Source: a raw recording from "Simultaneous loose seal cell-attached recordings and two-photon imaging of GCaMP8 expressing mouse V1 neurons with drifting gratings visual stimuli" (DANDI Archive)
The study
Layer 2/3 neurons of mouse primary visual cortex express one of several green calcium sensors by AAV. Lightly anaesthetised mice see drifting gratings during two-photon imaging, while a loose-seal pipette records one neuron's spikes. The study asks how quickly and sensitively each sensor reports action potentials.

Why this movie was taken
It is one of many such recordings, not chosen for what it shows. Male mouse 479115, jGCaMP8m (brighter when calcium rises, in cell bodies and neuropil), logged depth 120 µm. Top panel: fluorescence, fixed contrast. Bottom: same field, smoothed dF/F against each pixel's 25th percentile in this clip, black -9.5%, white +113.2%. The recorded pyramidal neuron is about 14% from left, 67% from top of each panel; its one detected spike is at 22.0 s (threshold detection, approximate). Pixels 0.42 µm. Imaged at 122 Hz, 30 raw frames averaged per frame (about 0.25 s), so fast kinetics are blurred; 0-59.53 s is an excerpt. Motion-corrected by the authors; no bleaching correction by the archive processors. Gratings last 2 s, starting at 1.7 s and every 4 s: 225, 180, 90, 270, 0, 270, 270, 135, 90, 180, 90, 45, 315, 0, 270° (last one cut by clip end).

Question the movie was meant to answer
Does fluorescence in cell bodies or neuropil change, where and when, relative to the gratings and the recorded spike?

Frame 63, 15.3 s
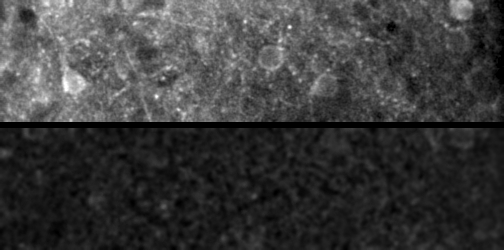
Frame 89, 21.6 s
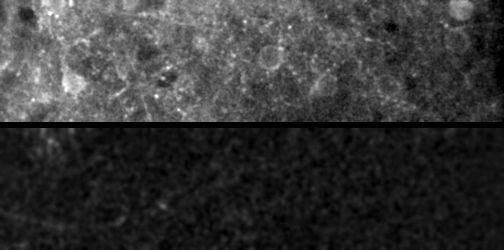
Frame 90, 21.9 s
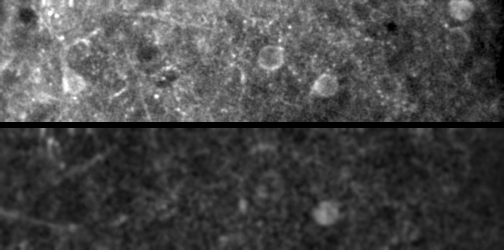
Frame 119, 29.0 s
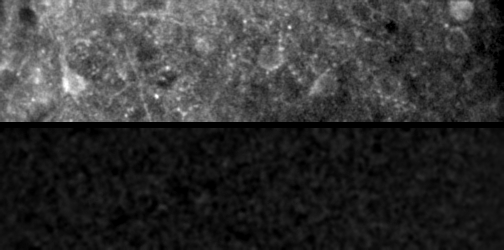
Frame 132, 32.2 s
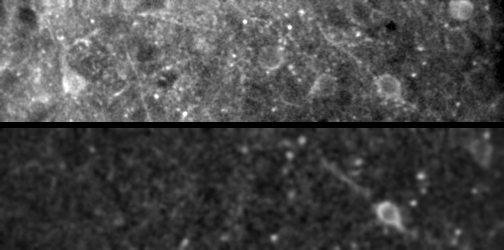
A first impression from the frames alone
One set of probable boutons switches on together, often 0.5-0.8 s after a grating ends. Frames: the same isolated puncta flare and fade together at about 12.3, 24.3, 32.5, 36.2, 48.2 and 56.3 s. These times cluster after offset following 6 of 14 completed gratings of differing direction, while static structures keep their contrast. The flares often come with no strongly active soma in view. Known: action potentials invade an axon arbor and load its boutons nearly together, so one axon or a synchronised group would look like this. Inference: an unseen neuron may give a delayed, unreliable rebound or offset burst, or a recurring network event after visual drive ends. The background does not explain this delay. With a fixed 4 s cycle, spontaneous events cannot be excluded.

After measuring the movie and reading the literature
Bouton set fires during or after gratings
About fifteen tiny bead-like spots spread over 165 µm of mouse visual cortex light up together, as the contacts of one nerve fibre would, after 6 of 14 completed moving-stripe stimuli and during 5 of 15, and five of those six later flashes come with a brightening of the surrounding tissue.

A scattered constellation of bouton-sized spots in this field behaves as one unit. Seeded on two events, fifteen spots spanning 165 by 46 µm rise and fall together, with a median pairwise correlation of 0.84 against 0.04 for static bright spots. In each of nine strong events 14 or 15 of 15 take part. The image moves by no more than 0.1 pixel.

The first reader was right about the delayed flashes but gave half the story. There are eleven events. Six begin 0.27-0.65 s after a grating ends (6 of 14 offsets); five begin 0.67-0.93 s after one starts. At every threshold tried, no event falls in the rest of the blank. That is unlikely for randomly timed events (p about 0.0004, post hoc). Two events, at 22.6 and 24.4 s, are weak.

The delayed flashes are not private. With spots and named cell bodies masked, neuropil peaks after five of these six offsets and none of the other eight (p=0.003). Pixels far from any spot show it in four or five of six, so stray light from the spots is not enough. One cell body at lower right joins at 32.3 and 36.2 s but not in the other four, so it is not the sole source. I infer an axon of a neuron not identified in view, taking part in an intermittent local offset event. An intrinsic rebound is not needed, nor excluded.

Strict unity of one axon is not established. One shared time course explains 97.4% of event energy, less than the 99.5% or more expected from one source plus noise, and clipped pixels do not account for this. Boutons on one axon are reported to differ in some events (PMC12488484), but several axons remain possible.

Among five other movies none shows a comparable set. One has a six-spot set with two of three events after offsets, too few to judge. One of five, the same one, shows an excess of neuropil peaks after offsets; four do not.

Could processing have made this? Averaging 30 raw frames merges near-simultaneous onsets, so synchrony is shown only to 0.25 s. It cannot create separate spots or place events after offsets. The one-minute excerpt and fixed 4 s cycle limit the timing claim. Clipping lowers peaks but not event times.

The source paper, read by keyword, does not describe this. The nearest opened paper reports delayed V1 activity after flashed gratings in awake mice (PMC4537103). What is left is an instance of a known kind, not a new principle.

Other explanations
1. Several synchronous axons (about 30-35%). For: neuropil and, in 2 of 6 OFF events, one soma are co-active; rank-1 residuals exceed noise even without clipping; ON-event seeds include 9 of 21 puncta outside the set. Against: 14-15 of 15 puncta take part in all nine strong events, while neuropil also peaks in gratings where they stay dark.

2. Spontaneous or anaesthetic up-state events falling after offsets by chance (about 10%). For: OFF events are unreliable (6 of 14), not direction-consistent, and 4 of 5 other movies have no neuropil excess after offset. Light isoflurane with chlorprothixene; fixed 4 s cycle. Against: no event at any threshold falls in the blank outside 0.2-0.75 s after offset. A rhythm reset by the stimulus remains possible.

3. Intrinsic rebound of the unseen cell as sole cause (10-15%). For: three strong ON trials (25.7, 37.7, 41.7 s) have no OFF event. Against: ON and OFF amplitudes are uncorrelated over 14 trials (rho 0.00); neuropil rises in 5 of 6. Not testable without membrane potential.

4. Axon of the soma at (390,89) (under 5%): inactive in 4 of 6 OFF events.

5. Motion, focus or display artefact (under 2%): shifts at most 0.1 px, static spots unchanged, unclipped puncta agree.

6. Dendritic spines (about 5%): isolated spots 165 µm apart with no visible parent dendrite argue against.

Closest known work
Nearest opened: PMC4537103 (Funayama 2015; passages read). Same: delayed V1 activity hundreds of ms after a visual stimulus, including L2/3. Differs: awake mice, flashed gratings, membrane potential and somatic Fura-2, response lasting about 2 s; no boutons in the passages read, no grating-offset alignment.

PMC12488484 (passages read). Same: boutons on one axon share most calcium events. Differs: corticostriatal, awake; reports bouton-specific events, so imperfect correlation does not rule out one axon.

PMC12369306 (passages read). Same: anaesthetised mouse V1, variable activity after an input ends. Differs: rebound follows optogenetic activation of interneurons; spikes, not axons.

PMC5519560 (passages read): coherent neuropil responses in lightly anaesthetised V1; no offset result in the passages found.

PMC8918919 (passages read): thalamic axons in V1 under isoflurane/chlorprothixene, imaged at 2 Hz; no offset result found.

PMC9072422 (abstract only): ON/OFF domains for luminance in mouse V1.

Left as new: only the instance, one bouton set carrying both during-grating and after-grating bursts, the latter paired with neuropil peaks in 5 of 6 cases.

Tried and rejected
Measurements against the reading or null: rank-1 fit below the single-source null, with and without clipped puncta. ON/OFF trade-off rho 0.00; graded neuropil-OFF correlation rho 0.49, p=0.07, weaker than the peak-based test; 4 s phase concentration p=0.32, because ON and OFF bands lie about half a cycle apart. No post-offset neuropil excess in 4 of 5 other movies, and no comparable bouton set in any. Direction: no consistent OFF tuning (90 degrees gives OFF, OFF, then ON; 0 gives nothing, then OFF).

Rejected: soma at (390,89) as sole source; motion. The looser detector (54 candidates) mixed in unrelated processes and was replaced. The first cluster search in other movies picked up drift and was repeated with a different detector. Seeds came from two OFF events, so z at 32.3 and 36.2 s is not independent; the other nine events are held out. My earlier suggestions that clipping might explain the rank-1 shortfall, and that the same-mouse movie might repeat the neuropil effect, did not survive checks.

